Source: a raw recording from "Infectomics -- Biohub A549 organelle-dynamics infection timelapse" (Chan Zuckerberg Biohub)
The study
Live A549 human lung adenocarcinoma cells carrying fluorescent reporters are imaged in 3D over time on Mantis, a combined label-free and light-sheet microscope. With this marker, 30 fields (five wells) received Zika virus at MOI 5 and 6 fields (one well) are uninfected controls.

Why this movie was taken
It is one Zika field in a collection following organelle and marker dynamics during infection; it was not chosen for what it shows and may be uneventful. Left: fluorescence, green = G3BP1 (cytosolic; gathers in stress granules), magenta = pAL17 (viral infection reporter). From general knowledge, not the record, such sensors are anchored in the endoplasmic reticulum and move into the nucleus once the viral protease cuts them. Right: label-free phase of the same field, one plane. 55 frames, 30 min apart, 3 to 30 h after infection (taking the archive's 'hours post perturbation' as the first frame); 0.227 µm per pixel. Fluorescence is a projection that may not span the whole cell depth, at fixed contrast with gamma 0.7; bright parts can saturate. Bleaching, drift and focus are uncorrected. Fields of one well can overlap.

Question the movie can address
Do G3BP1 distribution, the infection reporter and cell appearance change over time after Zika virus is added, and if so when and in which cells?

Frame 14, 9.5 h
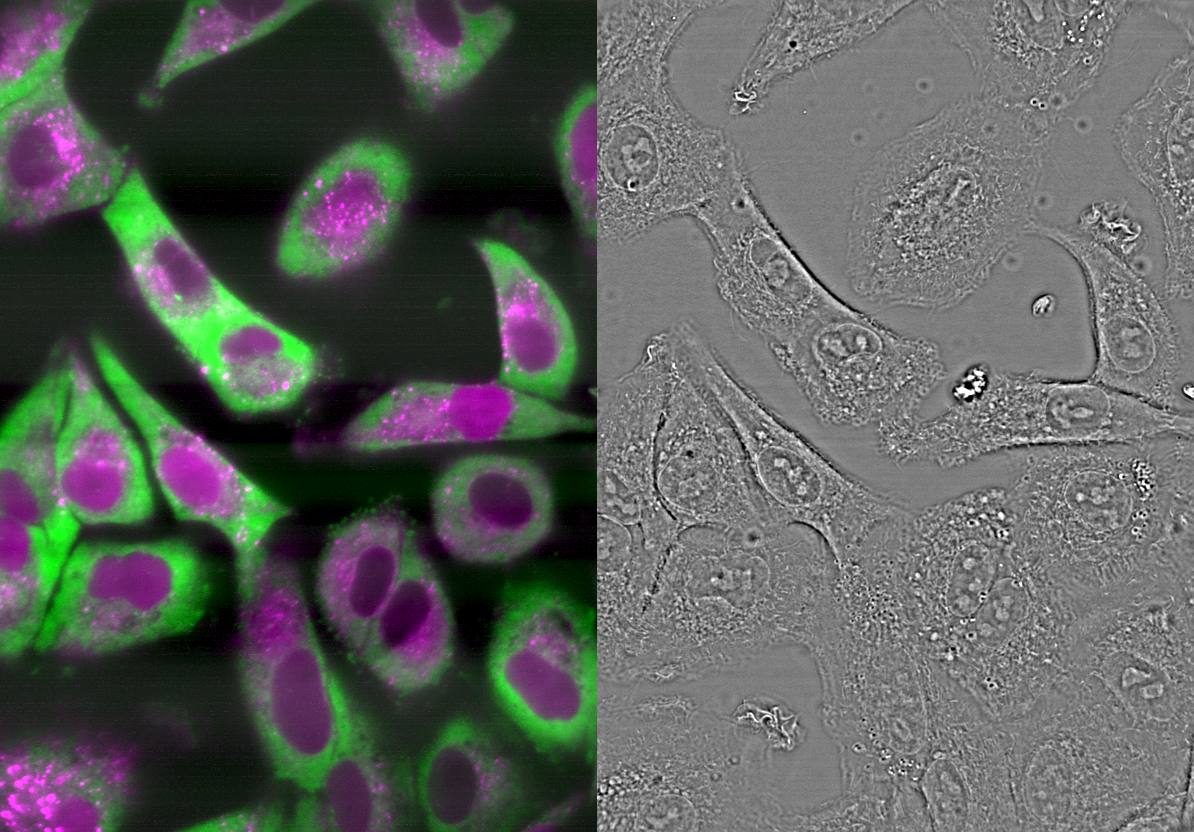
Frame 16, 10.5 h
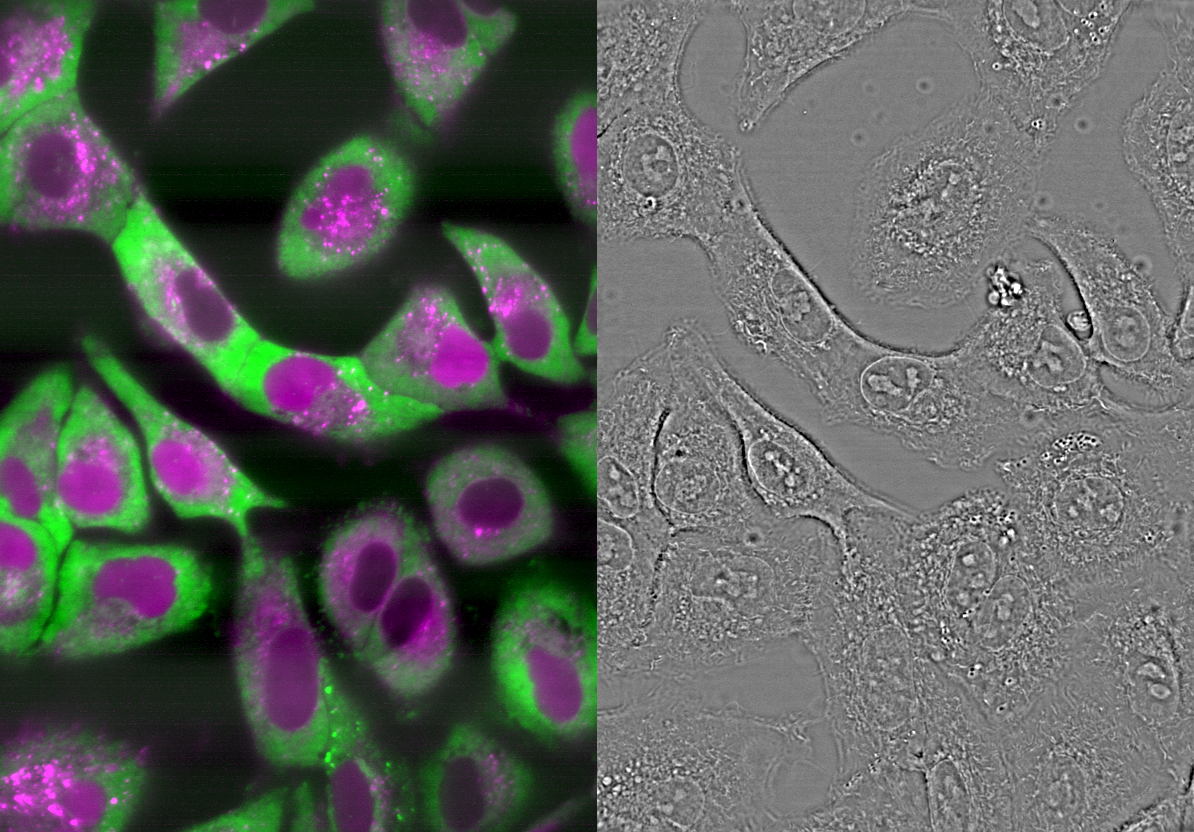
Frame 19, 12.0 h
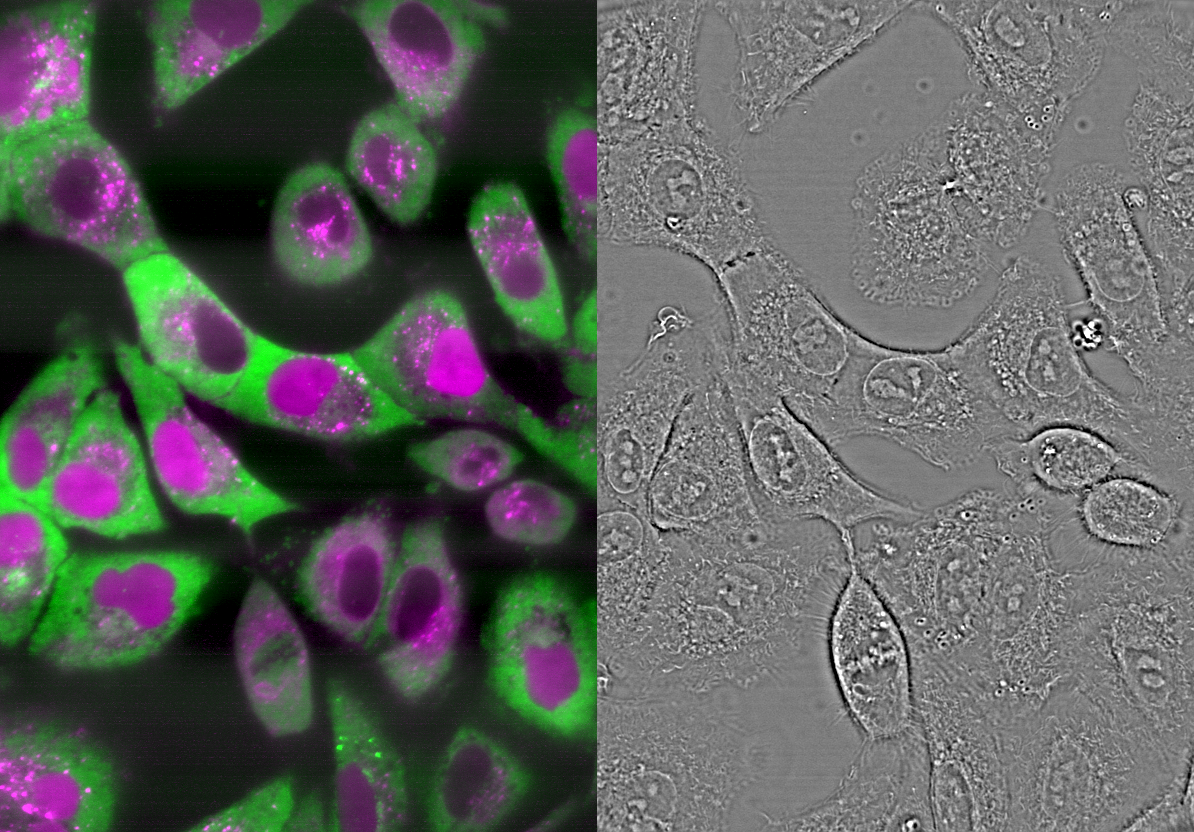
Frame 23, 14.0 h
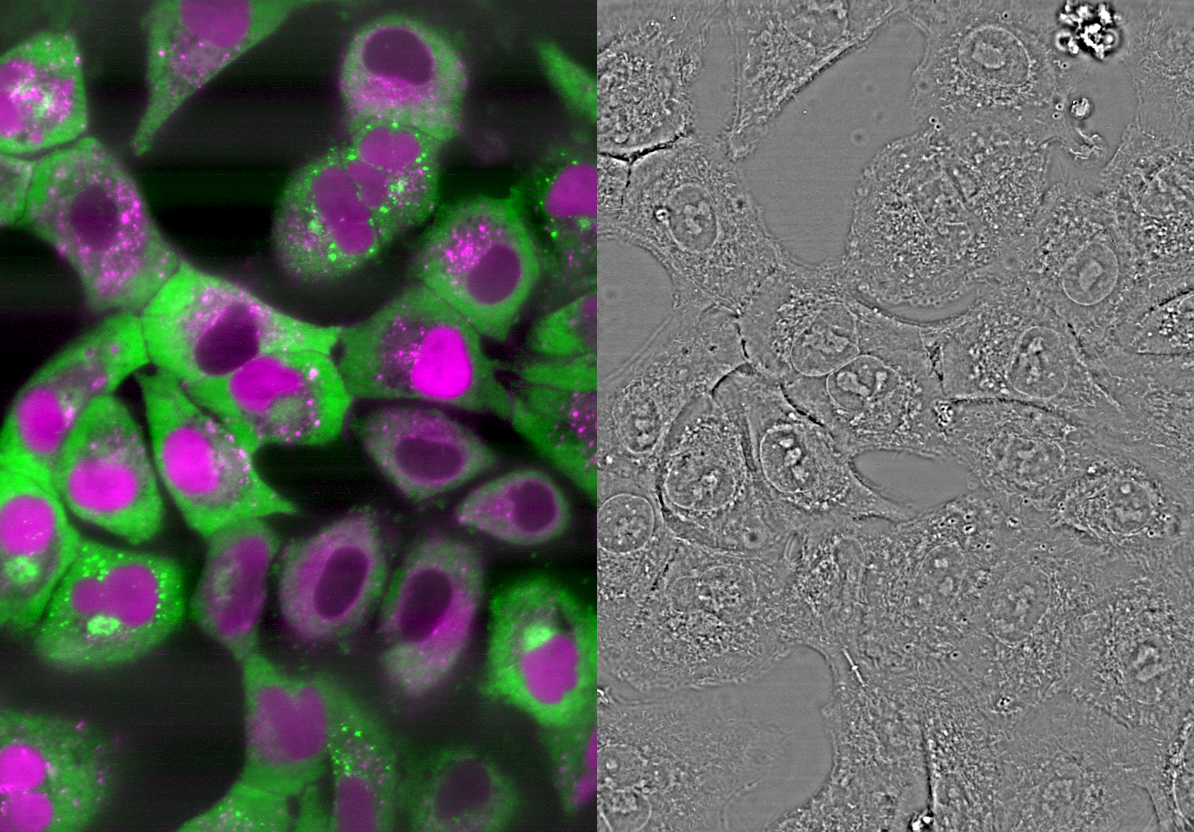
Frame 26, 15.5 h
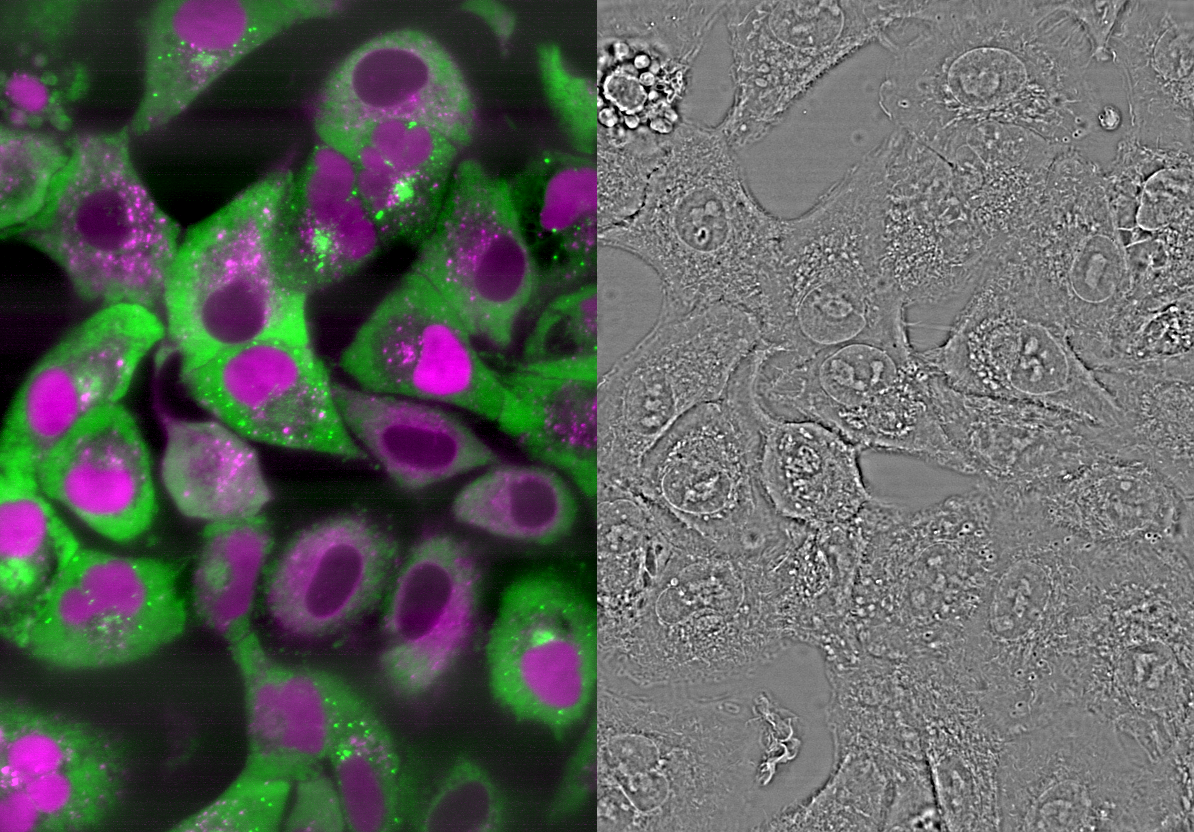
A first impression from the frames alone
An early, very strong protease reporter cell resists G3BP1 condensation for about 17 h and survives to the end. Seen: nuclear pAL17 is high by 9.5 h and very bright by 13-14 h, yet G3BP1 stays mostly diffuse until foci are clear at 27.5 h, after small vacuoles appear at about 26 h. The large punctate cell's daughters, with only moderate nuclear pAL17, condense G3BP1 by 13-14 h, and several moderately positive cells die by 26 h. Reporter strength therefore does not predict condensation or death here, and the delay is far longer than the roughly four hours in the summary. Inference: viral protein may actively suppress stress granules until late, or this cell's low G3BP1 level may lie below a condensation threshold. Reporter expression also differs between cells.

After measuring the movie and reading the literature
One bright infected cell delays stress dots 17 hours
One Zika-infected lung cell switched on its infection reporter early and very strongly, yet its stress-granule protein stayed evenly spread for about 17 hours before gathering into dots; 29 of 51 reporter-positive cells in five fields also took over 4 hours or showed no dots while followed, but only 5 of 51 stayed dot-free for 17 hours or more.

First, what is missing. The cause was not tested: no marker of dsRNA sensing or viral load exists here. The link between reporter strength and delay failed on all cells (within-well P = 0.077; nuclear/cytoplasmic ratio P = 0.49).

The cell itself is real and was largely read well. Its nucleus is followed without a gap from 9.5 to 28 h, then by eye to 30 h. The reporter is at about half its maximum at 9.5 h and peaks at 14.5 h, 48th of 51 cells early on. Over these hours G3BP1 is smooth. In six sampled frames to 27 h the strongest spot is 0.61 of cytoplasmic level; from 27.5 h spots reach 2.4-4.0 times it. The 17-18 h wait and abrupt switch stand for dots large enough to resolve; the projection could hide smaller or deeper ones. Vacuoles begin near 24 h, not 26 h, and the cells dying beside it were as bright, not moderate.

It is an extreme within a broad range. Of 51 reporter-positive tracks in five Zika fields, 22 show foci within 4 h, 11 later, and 18 none while followed. Delays over 4 h or absence occur in all five fields, but 17 h or more in only 5 of 51 cells, and only the target is seen switching so late. One uninfected field gave no positive tracks. Seventeen of 20 cells with bright peak signal are delayed or dot-free against 12 of 31 dimmer ones, but peak signal grows with follow-up. A weak inverse relation is suggested, not shown; the expectation that more reporter brings earlier foci is not met. Low G3BP1 is not a general explanation, as early formers do not have more, although this cell's level rose shortly before its dots.

Inference: sensing through PKR or RNase L probably trips late, or is held off by viral proteins. This agrees with print: 10% of Zika-infected A549 contain granules at 24 h (PMC10830107), similar in Huh7 (PMC6613768); eIF2alpha phosphorylation is late and PKR-dependent (PMC10653888); NS2B is reported to inhibit granules (PMC11236161, abstract). The dots may be RNase L bodies rather than stress granules (PMC7008361).

So the absence of granules in most infected cells is known. What I did not find in print is their timing per cell against a live protease reporter. The decisive test is a blinded survival analysis of all 30 fields, timed from each cell's own half-maximum, with RNase L and PKR knockouts. A solid single-cell observation of moderate interest, and mostly a live view of known heterogeneity.

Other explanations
1. Reporter expression level: a high-expressing cell is bright and detected earlier, lengthening the apparent delay. For: the nuclear/cytoplasmic ratio separates groups poorly (P 0.49 on all cells). Against, for the target: its ratio is also high (5.3, 45th of 51). About 50% for the population trend, 10% for this cell alone.
2. Low G3BP1 below a condensation threshold. For: starting level 10th of 51; cytoplasmic level rose from 84 at 22.5 h to 133-145 at 25.5-27 h, just before foci, though the areas sampled differ. Against: the level was 109 at 14 h without foci, and early formers do not have more G3BP1 than delayed cells (234 vs 305, P 0.15). About 15%.
3. Projection or focus: foci outside the imaged depth, or too small for the reduced pixels, would be missed, so the onset is that of resolvable foci. Against: neighbours in the same frames show sharp foci. About 10%. 3D data not available.
4. Wrong cell followed: under 3%.
5. Dots are RNase L bodies rather than stress granules: small, round, many, and wild-type A549 makes these after dsRNA (PMC7008361, PMC10830107). Changes name and trigger, not timing. About 50%; untested.
6. Late foci are a by-product of vacuolation or dying. For: vacuoles precede foci by about 3 h. Against: tracks 19 and 24 carry foci for 16-18 h without dying. About 20% for the target's onset.

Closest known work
Nearest opened: PMC10830107 (passages read): A549; 10% of ZIKV-infected cells contain stress granules at 24 h and nearly all infected cells with granules are p-eIF2alpha positive; describes RNase L bodies in wild-type A549. Same: most infected cells lack granules. Differs: fixed cells, no infection history per cell. Left as new: per-cell timing of G3BP1 dots against a live protease reporter, shown well for one cell and roughly for 51.
PMC6613768 (passages read): Huh7, fixed at 24 h, about 10% with TIA-1 granules, 1-25% across markers; arsenite granules restricted; G3BP1 in replication complexes. No time course per cell.
PMC10653888 (passages read): A549, p-eIF2alpha after 12 h, peak 24 h, PKR-dependent, only partly overlapping envelope-positive cells.
PMC7008361 (passages read): live A549 granule timing per cell after poly(I:C), means 261 and 400 min; not virus.
PMC8177694 (passages read): dengue-infected A549 cells differ in RNase L activation; viral RNA not significantly lower in those that activate it.
PMC11236161 (abstract only): NS2B-PP1alpha dephosphorylates eIF2alpha and inhibits granules.
PMC9640912 (abstract only): live protease-cleaved flavivirus reporter; abstract does not mention G3BP1.
PMC5225315 and PMC8857493 (abstracts only): translation repression uncoupled from stress responses; VCP-NPL4 and granule disassembly.

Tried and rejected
Automatic spot counts in rings round nuclei and in whole-cell masks were contaminated by neighbours and edges; replaced by hand-drawn areas (target) and reporter-hidden montages (others). A first nuclear detector outlined background gaps; a second accepted granular reporter patches, even in uninfected cells; stricter criteria gave 0 tracks in the control. Of 55 tracks starting by frame 37, 51 were scored; 38, 63, 64 and 65 were set aside as unclear, and 63-65 look dot-free, so the split is approximate. Some non-formers (46, 55) show faint possible dots. Tracks 0, 2, 8, 9 and 10 in the main movie include neighbours and possible sister cells, so are not independent. Among the 33 formers, delay rises with peak reporter (Spearman 0.41, P 0.017), not relied on because peak grows with follow-up. Full survival analysis was not done: tracks end by lost segmentation as well as death. A delay measured from each cell's own half-maximum, a second scorer and 3D data are the missing tests.

